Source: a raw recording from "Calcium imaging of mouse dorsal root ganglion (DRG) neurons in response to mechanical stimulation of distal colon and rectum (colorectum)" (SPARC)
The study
The authors image dorsal root ganglia (DRGs) still connected to the mouse colorectum ex vivo, stimulate the colorectum mechanically and then chemically, and map the responding sensory neurons.

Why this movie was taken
It is one of many recordings collected to characterise colorectal afferents in thoracolumbar and lumbosacral DRGs. Here an L1 DRG is filmed in widefield during mucosal shear (fluid flow along the colorectal lining; stimulus inferred from the file name). VGLUT2 neurons express the calcium sensor GCaMP6f (brighter when calcium rises). Only a small share of a ganglion's neurons serve the colon. Top: fluorescence, reduced in size. Bottom: the same field aligned, showing each spot's rise over baseline relative to its surroundings (black none, white 4%), lightly smoothed; it hides field-wide changes, and movement, focus shifts or debris can light it up. Rings or crescents there are probably dust. 175 frames, 0 to 34.8 s, one kept in 12, so brief events can be missed. Stimulus onset and scale are not recorded, and the record's frame rate does not fit this file. The recording may be uneventful.

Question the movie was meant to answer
Do any neurons in this ganglion change their calcium signal during mucosal shear, and if so which, when and for how long?

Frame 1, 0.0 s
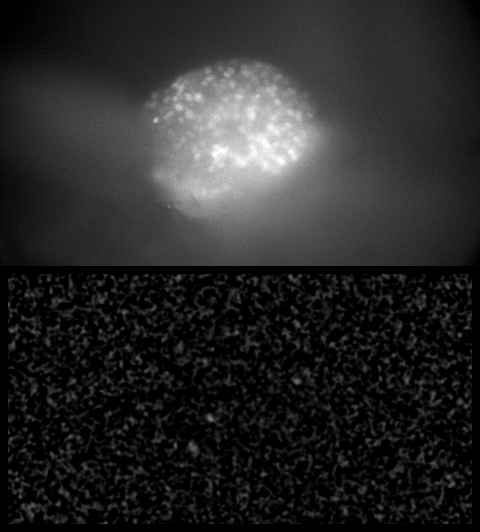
The L1 dorsal root ganglion holds the cell bodies of sensory neurons whose axons run out to skin, muscle and viscera and centrally into the spinal cord. In mice, the few that serve the colorectum reach it mainly through the lumbar splanchnic nerves. Shear along the mucosa should deform their endings and open mechanically gated channels. If spikes follow and invade the soma, voltage-gated calcium channels open, and GCaMP6f brightens within a fraction of a second, then fades as calcium is pumped out or sequestered. In a closely similar colorectum-to-ganglion preparation, GCaMP6f separated single spikes at up to 4 per second, while faster trains fused into one larger rise (PMC6513768). A small, brief rise may therefore be one or a few spikes, and a tall plateau a train.

At the start, the ganglion appears near rest. Many round VGLUT2 somata glow above a diffuse haze, but this brightness reflects sensor expression, resting calcium, depth and light from out-of-focus cells, not firing. The relative-change map is mostly noise, with three faint compact spots inside the ganglion: two in its lower part and one near the edge opposite. They could be neurons with slightly raised calcium, perhaps from ongoing activity, or bright cells shifted slightly against baseline. One frame cannot decide, and whether shear has begun is unknown. A convincing response would be soma-sized, rise quickly and decay in place.

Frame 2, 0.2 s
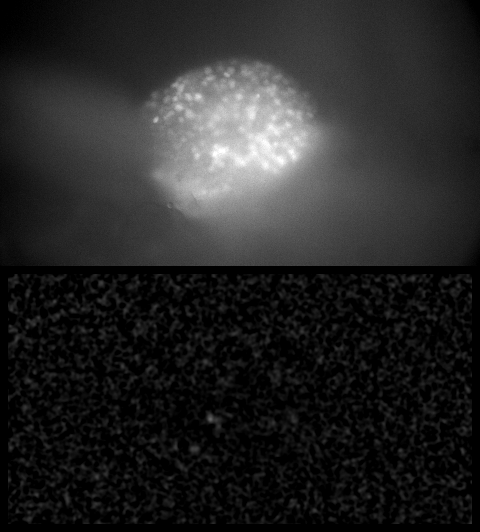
No neuron in the ganglion shows a new calcium rise over this fifth of a second, so there is still no sign of an afferent freshly recruited by shear. The faint spot near the edge drops from about a third of the scale into the noise. The ganglion does not visibly shift between the two frames, so a soma losing the last calcium from earlier spikes explains it at least as well as movement. The first frame is noisier, however, and a fall this quick could be noise.

The two lower spots persist in roughly the same places at only a small fraction above baseline, the lowest a little dimmer. That persistence makes random noise less likely for them. They could be somata clearing calcium from earlier spikes, but slight displacement of bright cells or tissue edges would look similar. Elsewhere the somata keep their resting pattern, as expected if shear has not begun, or if few of these neurons supply the colon.

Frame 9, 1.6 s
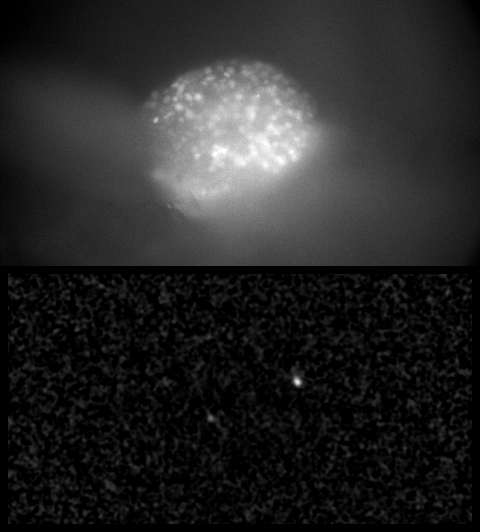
One neuron near the edge of the ganglion, close to where the tissue tapers on the side away from the broad nerve-like band, has probably fired a burst. Its relative signal is indistinguishable from noise at 0.6 s, faint at 0.8 s, strongest around 1.2 to 1.4 s and slightly lower by 1.6 s. A climb over several tenths of a second suggests calcium entering with successive spikes faster than the soma can clear it, with the slight drop perhaps marking slower firing. The rise is only about 4% here, but haze from out-of-focus cells dilutes it. Tissue movement should have lit many bright cells together, so one compact, stationary spot favours real activity. The dim extension on one side could be its proximal axon, a neighbour or scattered light.

Shear could have driven this cell, but spontaneous firing fits equally well without a known onset. Of the two lower spots, the lowest has faded, while the other stays weak and steady, more like a displaced bright cell than a transient.

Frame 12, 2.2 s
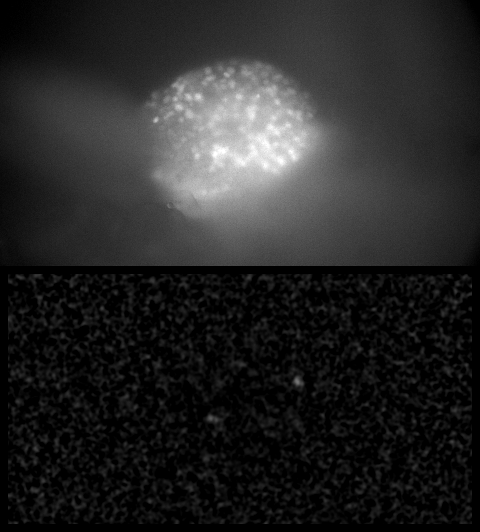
The neuron near the tapering edge has largely stopped firing, or slowed sharply, and its soma is now clearing the calcium that entered during the burst. Its relative signal drops through 1.8 s to roughly half its 1.6 s level by 2.0 s, then holds about there at 2.2 s, still in place and soma-sized. A loss of about half in under half a second is in the range expected for GCaMP6f releasing calcium as pumps and internal stores take it up. The pause in the decline may reflect a few late spikes or a slower clearance phase, but the difference is close to noise.

This rise and fall in place strengthens the case for a real transient of about a second or more. A brief burst could be a rapidly adapting response to shear or spontaneous firing. The weak lower spot persists without a comparable decay, and no other neuron joins in, so any recruitment remains very sparse.

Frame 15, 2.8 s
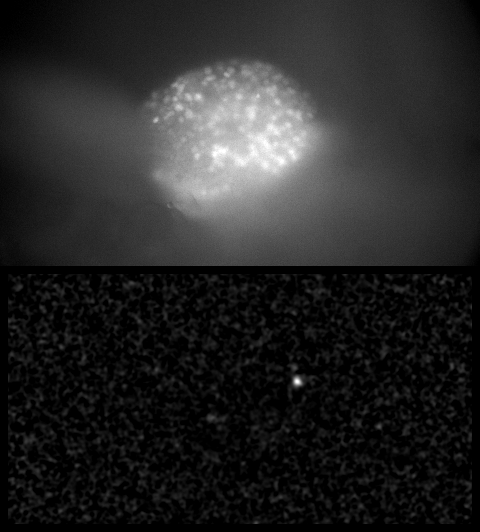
The neuron near the tapering edge is firing again before its soma has cleared the calcium from the first burst. Its relative signal climbs at each step from about half scale at 2.2 s to near or at the 4% ceiling at 2.8 s, in the same place and at the same soma size. This gradual climb suggests a new train of spikes letting calcium in faster than it can be removed. My earlier reading that the cell had largely stopped was too strong: the levelling at 2.2 s may have been the start of this second rise.

Two rises roughly 1.5 s apart make a single rapidly adapting discharge less likely. Shear that fluctuates, sustained but irregular firing, or spontaneous bursting could each produce this pattern.

A faint spot just beside the cell at 2.6 and 2.8 s may be its axon, a neighbour or scattered light. The lower spot stays weak, and no other neuron clearly joins in.

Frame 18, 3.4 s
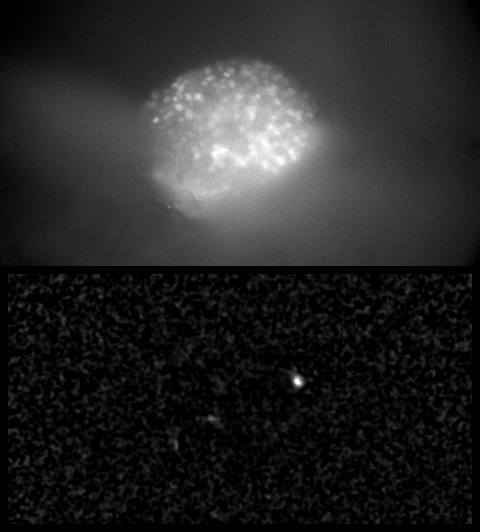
The neuron near the tapering edge is probably still firing, its spikes admitting calcium at least as fast as the soma can clear it. Its relative signal stays at or near the 4% ceiling from 2.8 to 3.4 s, whereas after the first burst it fell by about half in 0.4 s, so a lone brief burst at 2.8 s should have begun to fade. The bright area widens slightly, consistent with calcium still climbing, but the ceiling hides the true peak. This second discharge looks longer than the first, favouring sustained or irregular firing, though whether shear drives it remains unknown.

The faint spot beside the soma now looks more like a short streak pointing into the ganglion, perhaps its proximal axon, though a neighbour or scattered light remains possible.

The weak lower spot strengthens a little as a thin crescent appears near the ganglion's lower margin. Their shared timing and the crescent's shape suggest a slight tissue shift or dust rather than newly recruited neurons.

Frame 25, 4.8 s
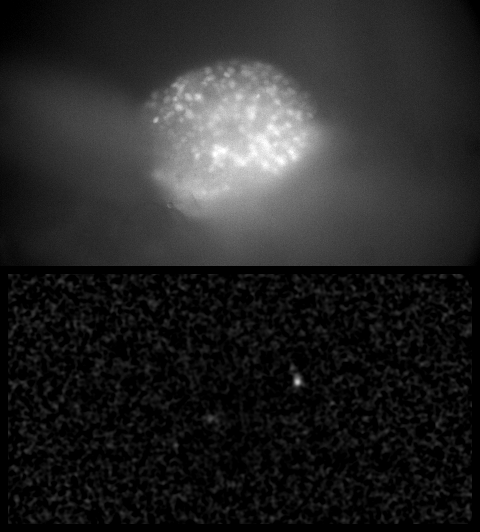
The neuron near the tapering edge is now winding down its second discharge, with calcium entry falling below the rate at which the soma clears it. Its signal holds at or near the ceiling until about 4.0 s, then shrinks and dims to roughly three quarters of the scale by 4.8 s. This fall is slower than the first, so spikes probably continue at a lower rate, or a larger calcium load is taking longer to clear.

A second neuron, a few cell widths farther into the ganglion, probably fires one or a few spikes: a compact spot appears at 3.8 and 4.0 s and is gone by 4.4 s. It is faint, but it rises sharply and fades in place as a small calcium load should. The lower crescent was already present before it, and the tissue does not shift as it appears, so movement is a weaker explanation.

The faint spot touching the main soma persists as that soma dims, which makes scattered light less likely and favours a neighbour or axon. The weak lower spot also fades.

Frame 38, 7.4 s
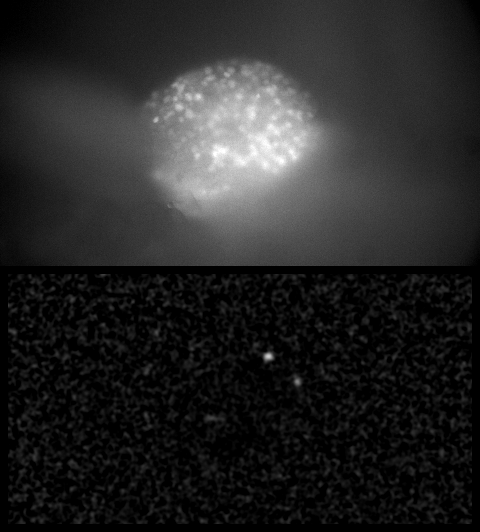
Another neuron, deeper in the ganglion, has probably begun firing. Its signal is absent at 6.0 s, faint at 6.6 and 7.0 s, then jumps to at least half the scale by 7.4 s, suggesting sparse spikes followed by a denser train. It is not the cell that flashed at 3.8 to 4.0 s: that one lies a cell or so nearer the edge and stays silent now. Three neighbouring somata on this side of the ganglion have therefore shown activity so far.

The neuron near the tapering edge keeps firing irregularly: its calcium recovers at 5.2 s, falls to about half scale by 6.0 s, rises again by 7.0 s and drops by 7.4 s. My reading that it was winding down was premature. It dims as the inner cell brightens, arguing against a shared shift or scattered light. Shear could recruit these endings at different times, but independent spontaneous bursting fits too.

The faint spot touching the first soma is almost gone by 5.2 s while that soma is bright, so its axon is a less likely source. The weak lower spot persists.

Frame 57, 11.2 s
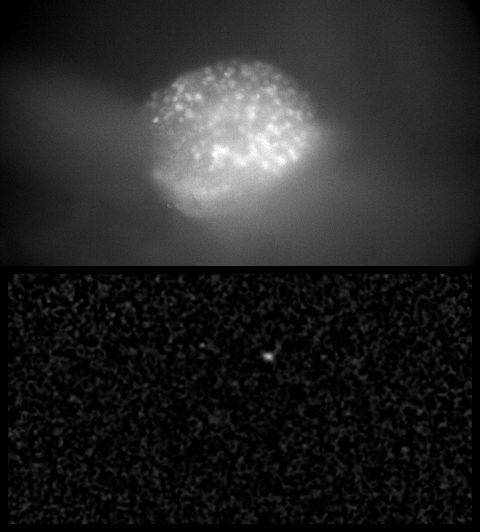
The inner neuron and the edge neuron keep firing on separate schedules, each apparently in its own series of spike trains. The inner neuron's calcium reaches the 4% ceiling by 8.0 s and stays at or near it to 9.2 s, then falls to about half scale by 10.0 s and partly recovers by 11.2 s. It never returns to baseline, which suggests sustained firing whose rate dips and picks up again.

The neuron near the tapering edge instead clears most of its calcium by 8.0 s, probably during a pause or a sharp slowing of firing. It then climbs again, staying high with small dips from about 9.4 to 10.2 s, and is back in the noise by 11.2 s.

Their opposite changes strengthen the case for two independent cells rather than tissue movement. Steady shear could drive one ending tonically and the other in bursts, but intrinsic spontaneous firing remains possible without a known onset. Inhibition between them is not needed to explain the partial alternation.

The weak lower spot has dwindled close to noise, a slow fade over many seconds unlike a spike-driven transient. A tiny spot among the bright somata nearer the nerve-like band rises and falls around 9.8 s and returns at 11.2 s. Two brief rises in one place could be another neuron firing a spike or two, but it is too faint to count as a responder.

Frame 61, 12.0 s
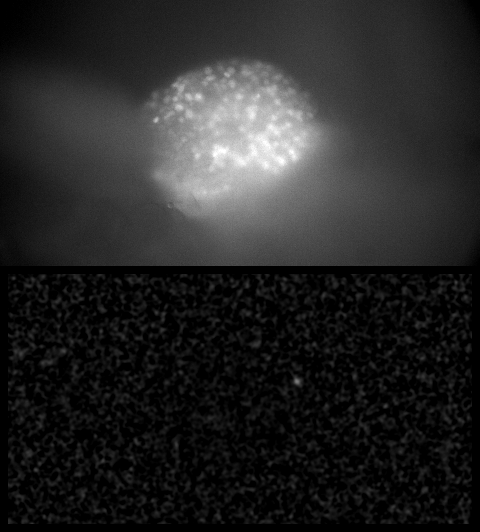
The inner neuron has stopped firing, or nearly so, and its soma is clearing calcium with little new entry. Its signal holds above half scale until 11.4 s, falls further by 11.6 s and is lost in the noise by 12.0 s. This is the first full return to baseline seen since its discharge began, so that long discharge has now been interrupted.

The neuron near the tapering edge starts a new burst as the inner cell fades. It is close to baseline at 11.4 s, rises over about half a second to nearly half scale at 11.8 s and is a little lower by 12.0 s. The climb is no steeper than its earlier ones and the peak is smaller, suggesting a short run of spikes. Another switch without a shared rise still favours independent firing, whether shear-evoked or spontaneous.

The tiny spot nearer the nerve-like band disappears by 11.8 s; a weak transient or slight displacement remains possible.

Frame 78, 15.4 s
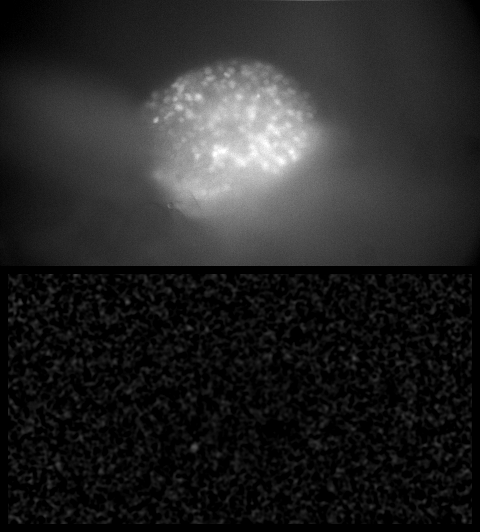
The inner and edge neurons are firing in shorter, weaker bursts and then fall quiet. The neuron near the tapering edge dips at 12.2 s, recovers to nearly half scale at 12.6 to 12.8 s, drops close to noise by 13.2 s, rebounds to about half scale at 13.8 s and is gone by 14.4 s. Rises about a second apart, each quickly lost, suggest a few spikes at a time with a small calcium load and little further firing.

The inner neuron's site shows only faint signal at 12.4 to 12.6 s and again at 13.4 to 14.4 s, perhaps a few spikes. The two sites dip together at 13.2 s, but the inner one outlasts the edge cell at 14.2 to 14.4 s, so this overlap does not require common drive. By 14.8 s both are silent. Waning shear, adaptation or a pause in spontaneous bursting would all fit.

At 15.2 to 15.6 s a weak compact spot appears in the lower ganglion, at the site of the lowest spot seen at the start. A rise and fall in the same place makes noise less likely; a neuron firing a spike or two is possible, but the change is only about 1%.

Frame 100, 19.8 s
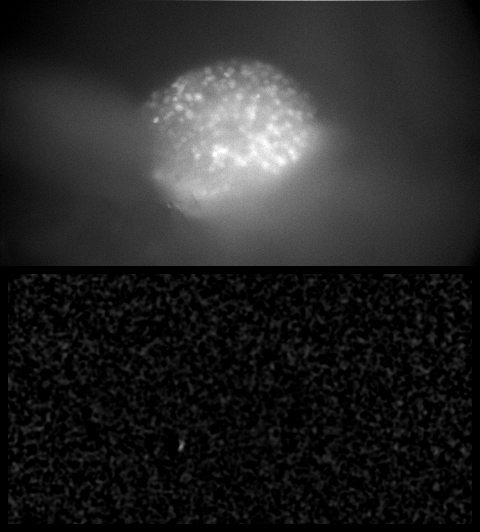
The inner and edge neurons each fire two last small bursts, then fall silent. Both rise near 15.8 s and again near 16.8 to 17.0 s, the inner cell to about a third of the scale and the edge cell to about a quarter. These rises are well below the earlier discharges but stand clear of noise at the two known sites, and one or a few spikes would be enough. Their shared timing could reflect a brief common input, or chance. Both sites are then at noise level from 17.8 s, apart from a possible flicker of the edge cell near 19.4 s, making this the longest quiet stretch so far. Ending shear, adaptation of the endings, or a lull in spontaneous bursting would each leave the somata near resting calcium like this.

In the lower ganglion, the spot of 15.4 s brightens again in the same place at 18.6 to 19.0 s. A second brief rise there makes a weakly active neuron more plausible, though the signal is only about 1%. The brighter streak at 19.8 s, a cell width or two away, has a dark partner beside it where a dark speck sits in the tissue image. That pairing marks debris or a tissue edge shifting, not a soma filling with calcium.

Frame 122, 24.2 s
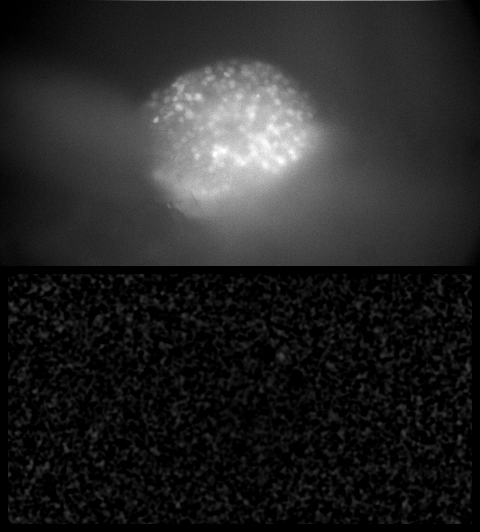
The ganglion is not fully silent: one neuron fires in small bursts after the lull, and it is the cell that flashed at 3.8 to 4.0 s, lying between the inner and edge neurons. Its signal is absent at 19.8 s, compact and about half of full scale at 20.6 to 20.8 s, and near noise by 21.6 to 22.0 s. It returns at 22.4 s, peaks higher at 23.0 s, fades by 23.8 s and is rising again at 24.2 s. Each rise and fall stays in place, as expected for a few spikes at a time whose small calcium load clears quickly. A faint spot just beside it, clearest at 21.2 to 21.6 s while this cell is dim, could be another weakly active cell.

The inner and edge neurons both stay at baseline throughout, so firing has passed to a different cell rather than resumed in the same ones. Shear reaching another ending, or independent spontaneous bursting, could explain that.

The lower streak fades by 21.2 s. The weak compact spot near it brightens again at 22.8 s, the third brief rise at that site since 15.4 s, though still only about 1%.

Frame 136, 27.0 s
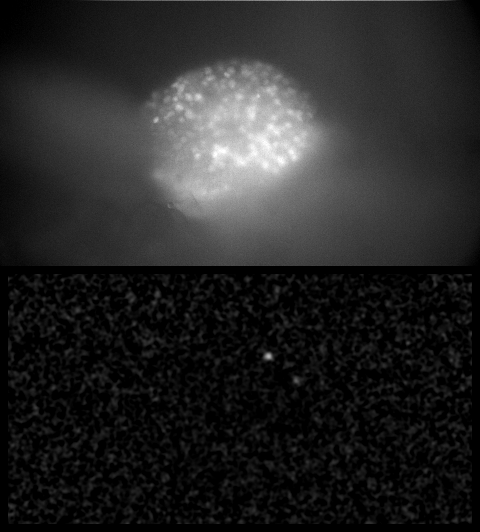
Two neighbouring neurons, a cell or two apart inside the tapering edge, are now firing in separate bursts. The one nearer the edge, active since the lull ended, peaks at nearly half scale at 24.4 s, is close to noise by 25.0 to 25.4 s, recovers by 25.8 to 26.0 s and is gone by 26.6 s, as expected for short bursts whose small calcium loads clear quickly. The inner neuron of 7 to 17 s now returns at its own site: faint at 25.6 s, it glows beside its neighbour at 26.0 s, then climbs to more than half scale by 27.0 s, suggesting a continuing spike train. Two separate spots at once, one rising as the other fades, make a single shifting cell unlikely.

A weaker compact rise at 26.8 to 27.0 s nearer the edge, at the original edge neuron's site, marks that cell's probable return. All three neurons have thus fired again since the lull. Renewed shear could re-excite several endings, but spontaneous bursting remains possible; the staggered timing favours separate cells either way.

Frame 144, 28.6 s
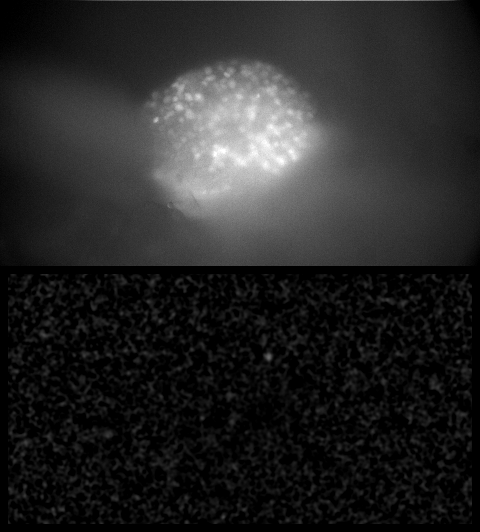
The two neighbouring neurons inside the tapering edge alternate, each firing short bursts. The inner one's calcium starts to ease at 27.2 s and is close to noise by 27.6 s, while the neighbour nearer the edge, silent at 27.2 s, brightens to about half scale at 27.6 and 27.8 s. That second cell is fading by 28.0 s, and the inner one is back at its own site at roughly half scale at 28.4 s, slightly dimmer by 28.6 s. The return to two fixed, separate places supports two cells. The neighbour loses about half its signal between 27.8 and 28.0 s. In ganglia like this one GCaMP6f recovers fast enough to separate spikes at up to 4 per second (PMC6513768), so a quick fall fits one or a few spikes and needs no change of focus.

The original edge neuron's site is still weakly raised at 27.2 s and lost by 27.6 s, which supports a brief, small burst at 27.0 s. Such short, unsynchronised bursts suggest independent intermittent firing, though uneven shear on separate endings could produce the same pattern.

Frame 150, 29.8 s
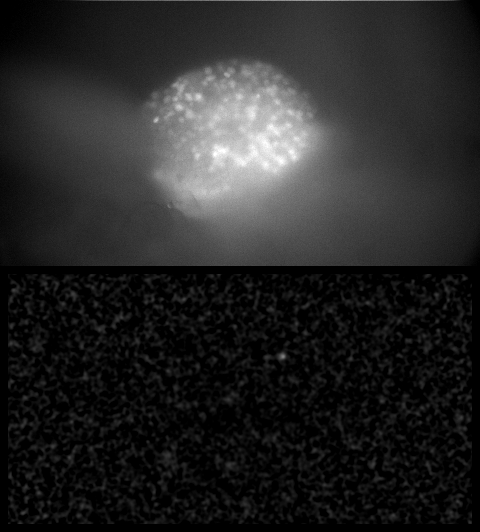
The two neighbouring neurons inside the tapering edge keep firing in short, separate bursts, and the handover now runs from the inner cell to the one nearer the edge. The inner cell's calcium is falling at 28.8 s and barely above noise at 29.0 and 29.2 s. It rises weakly at the same site at 29.4 and 29.6 s and is barely visible by 29.8 s, when its neighbour, at most faint at 29.6 s, reaches roughly half scale. Both sites are low together for a few tenths of a second, so one cell's pause does not require the other to fire, and chance overlap of two irregular trains could explain the turn-taking.

The rapid losses fit small calcium loads, each perhaps from one or a few spikes. The original edge neuron shows at most a weak flicker near 29.6 s. A faint, diffuse patch in the lower ganglion, gathering slowly by 29.4 s, is more likely slight tissue displacement than a new responder.

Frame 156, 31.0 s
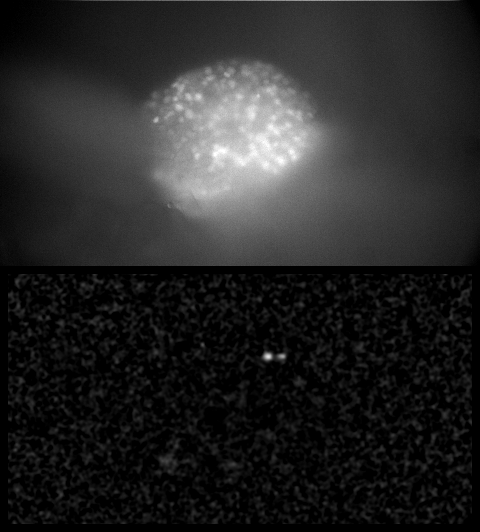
The two neighbouring neurons inside the tapering edge pause together, then begin bursting almost in step. The one nearer the edge holds at roughly half scale to 30.0 s, both are barely visible at 30.2 s, and both are lost in noise at 30.4 and 30.6 s. By 30.8 s the inner cell is back at about half scale with its neighbour faint. By 31.0 s the inner cell is close to the 4% ceiling, its strongest level since the lull, and its neighbour is above half. This steep rise suggests closely spaced spikes in both cells.

The shared onset weakens my picture of turn-taking: a pulse of shear reaching both endings could explain it, as could chance overlap of two irregular trains. In injured DRGs, neighbouring neurons can become electrically coupled, but the earlier separate bursts argue against strong coupling here. A focus shift is less likely, since the many other bright somata show no matching rise.

The diffuse lower patch stays weak without a clear transient, still favouring displacement. The original edge neuron remains quiet.

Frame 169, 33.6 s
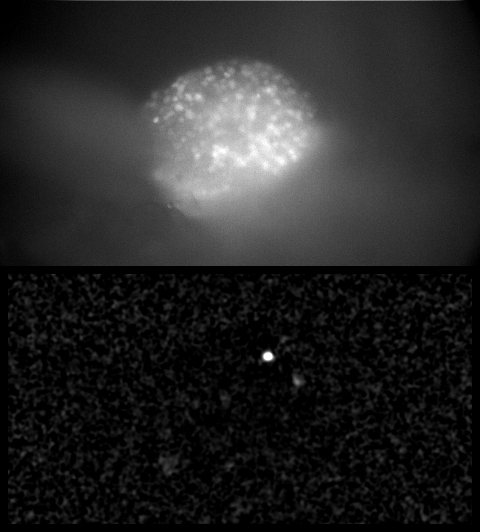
The inner neuron has entered its strongest discharge of the recording, probably a sustained spike train that brings calcium in at least as fast as the soma clears it. Its signal climbs from 31.0 s to the map's 4% ceiling by 31.8 s and stays there through 33.6 s, compact and in place. In the fluorescence itself, which does not clip, the soma peaks near 32.6 s at roughly 14% above its baseline relative to its surroundings, about twice its earlier discharge, and then sags slightly. Such vigorous late firing argues against lasting adaptation or rundown in this cell.

Its neighbour joins only briefly, strongest at 31.2 to 31.4 s, faint at 31.8 s and lost in noise by 32.4 s. That silence beside a strongly active cell argues against scattered light or strong electrical coupling; a shared pulse could still have started both, with only one ending continuing to fire.

Nearer the tapering edge, a weak spot at 31.8 s vanishes, then returns at 33.6 s to nearly half scale. It is probably the original edge neuron resuming small bursts. The diffuse lower patch strengthens slowly without a discrete transient, and whether shear drives any of this firing remains unknown.

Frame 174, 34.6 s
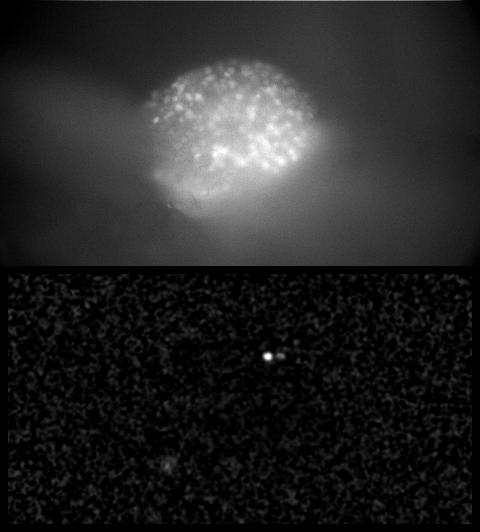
The inner neuron is easing out of its long discharge, with calcium entry slipping below clearance. It stays at the map's 4% ceiling through 34.4 s, then its bright area shrinks slightly by 34.6 s while its centre remains near the ceiling. In the unclipped fluorescence the soma has been declining since about 33.8 s and has lost roughly half its peak rise by 34.6 s, so the plateau in the map hides a discharge already ending. At least 2.5 s at that level still indicates sustained firing rather than one burst.

The original edge neuron completes a small burst: it holds at nearly half scale to 33.8 s, dims at 34.0 s and is lost in noise by 34.4 s. That rise and fall in place supports real activity. The inner cell's neighbour, at noise level at 34.4 s, returns to somewhat under half scale at 34.6 s, probably starting another burst, though it is seen only once.

Near the recording's end, activity remains clearest in three neurons firing on different schedules. Without a stimulus onset, shear-evoked and spontaneous firing cannot be separated. The lower patch brightens a little more, slowly and over a diffuse area, still more like displacement.

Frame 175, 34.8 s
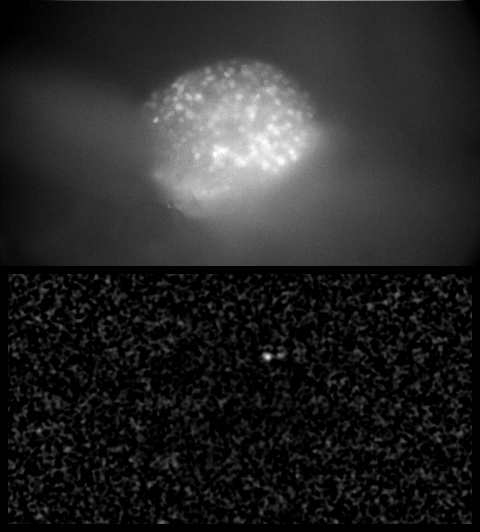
The inner neuron is probably still winding down at the recording's end, its calcium entry now below clearance. Its signal slips under the 4% ceiling and its bright area shrinks again, continuing the easing first seen at 34.6 s. Noise is higher across the whole map in this last frame, so the size of the drop is uncertain. The neighbour stays raised at its own site at somewhat under half scale, and this second sighting supports a small burst, while the original edge neuron remains quiet. The lower patch is barely above noise.

The movie therefore ends with activity unfinished. About three neurons near the tapering edge changed their calcium: intermittent bursts and seconds-long discharges, a lull around 17.6 to 19.8 s, then renewed firing. Such sparseness fits the small share of L1 neurons that serve the colon, but without a stimulus onset, shear-evoked firing cannot be told from spontaneous bursting.

